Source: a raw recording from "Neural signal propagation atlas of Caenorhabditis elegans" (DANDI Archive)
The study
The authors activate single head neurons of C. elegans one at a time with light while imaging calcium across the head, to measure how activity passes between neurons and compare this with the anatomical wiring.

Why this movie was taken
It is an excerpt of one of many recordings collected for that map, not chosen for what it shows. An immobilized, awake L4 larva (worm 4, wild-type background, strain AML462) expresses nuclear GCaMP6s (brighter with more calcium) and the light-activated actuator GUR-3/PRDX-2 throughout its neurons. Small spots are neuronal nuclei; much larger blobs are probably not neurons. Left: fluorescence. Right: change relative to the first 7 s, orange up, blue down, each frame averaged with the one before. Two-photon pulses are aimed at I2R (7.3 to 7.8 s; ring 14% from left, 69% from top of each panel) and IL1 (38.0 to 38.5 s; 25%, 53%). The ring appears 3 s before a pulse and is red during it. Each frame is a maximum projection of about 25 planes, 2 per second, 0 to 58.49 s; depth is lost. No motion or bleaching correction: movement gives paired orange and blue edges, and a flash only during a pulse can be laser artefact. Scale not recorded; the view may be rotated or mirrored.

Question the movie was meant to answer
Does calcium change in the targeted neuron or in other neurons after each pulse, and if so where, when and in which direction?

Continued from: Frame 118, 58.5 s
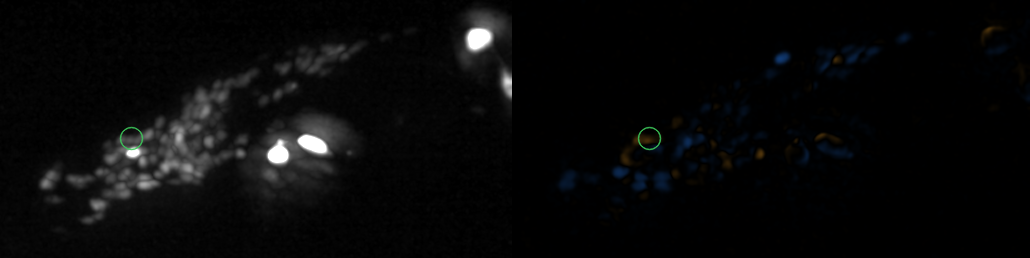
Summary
Neurons in the worm's head carry graded signals through synapses, gap junctions and neuropeptides, and nuclear GCaMP6s reports the resulting calcium changes with a lag. Light on GUR-3/PRDX-2 should depolarize one neuron at a time.

I2R's calcium rose from its pulse at 7.3 s, peaked at 8.5 to 9.0 s at about 3.5 times baseline, lost most of that by 13.0 s and was near baseline by about 19 s. A nucleus just behind it rose from about 10 s, stayed mostly 60 to 80% above baseline until 15 s and faded by about 22 s. A second cell on I2R's ganglion-facing side brightened from about 13.5 s, held a plateau near four times baseline from 16.5 to 23.5 s and shrank to a remnant by 36.5 s. IL1's pulse at 38.0 s produced no prompt rise. A gain appeared there from about 42.5 s, reached about double baseline near 52 s and had halved by the end.

The head flexed repeatedly, notably at 5, 11.5, 16, 40.5, 44 to 45 and 54.5 s, probably through muscle contraction. About ten nuclei dimmed by 30 to 60% by 35 to 43 s, and several then partly recovered. Uneven, partly reversible dimming points to depth movement or quieting more than bleaching.

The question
The movie answers this partly. I2R clearly responded with increased calcium: its nucleus brightened at 7.5 s and remained bright at 8.5 to 9.5 s, after the light ended. IL1 showed no convincing response: it stayed near baseline from 38.0 to 40.5 s, and its later gain was slow, varied with movement and spread toward an adjacent site. A saturated neighbour could hide a small change, and slow responses do occur in this data set.

Spread is unresolved. The nucleus just behind I2R rose 2 to 3 s after the pulse and the second cell about 6 s after it; either could be spontaneous. Nuclei at the head's edge and beside the large bodies also rose around 10 to 13 s, but they rose around flexes too. One nucleus toward the ventral cord fell by about 80% from roughly 16 to 20 s onward, without a change at IL1's pulse. This and the other decreases cannot be assigned to a pulse.

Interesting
1. The second cell beside I2R stayed active for about 20 s, much longer than I2R's main response. It is a separate nucleus, about one nucleus away, in tissue that hardly moved. It could be a pharyngeal partner, perhaps I2L, driven by I2R, or a spontaneously active cell. Synaptically, the pharyngeal neurons join the rest of the nervous system only through the RIP pair (PMC8989417), but predicted peptide signalling connects the two systems widely (PMC7615469), so slow peptide signalling is plausible. I am confident of the rise and unsure of its cause. Single planes, cell identification, repeated pulses and *unc-31* mutants, which are defective in dense-core vesicle release, would test this.

2. IL1's gain became clearer after the flex at 44 to 45 s. IL1 neurons are thought to be mechanosensory and are needed for head withdrawal (PMC4281349), so head strain might excite them, but a delayed light response, a neighbouring nucleus or depth shifts could mimic this. My confidence is low. Motion-corrected tracking with a calcium-insensitive nuclear marker, with and without muscle paralysis, would separate these.

3. The nucleus between the ganglion and the large bodies was raised twice, from about 9.5 to 20 s and again from about 40 s, and fell below baseline between. The head-edge nucleus also rose around 10 to 13 s and 44 to 47 s, outlasting the later flex. Both may follow the worm's motor state. My confidence is moderate for raised calcium and low for a link to either pulse. Tracking them in unstimulated worms alongside head movement would test this.

4. The nucleus toward the ventral cord lost most of its signal smoothly while staying in place. A neuron falling silent from an active state would do this, but so would slow loss from the imaged depth. Its nuclear marker signal in single planes would tell them apart.

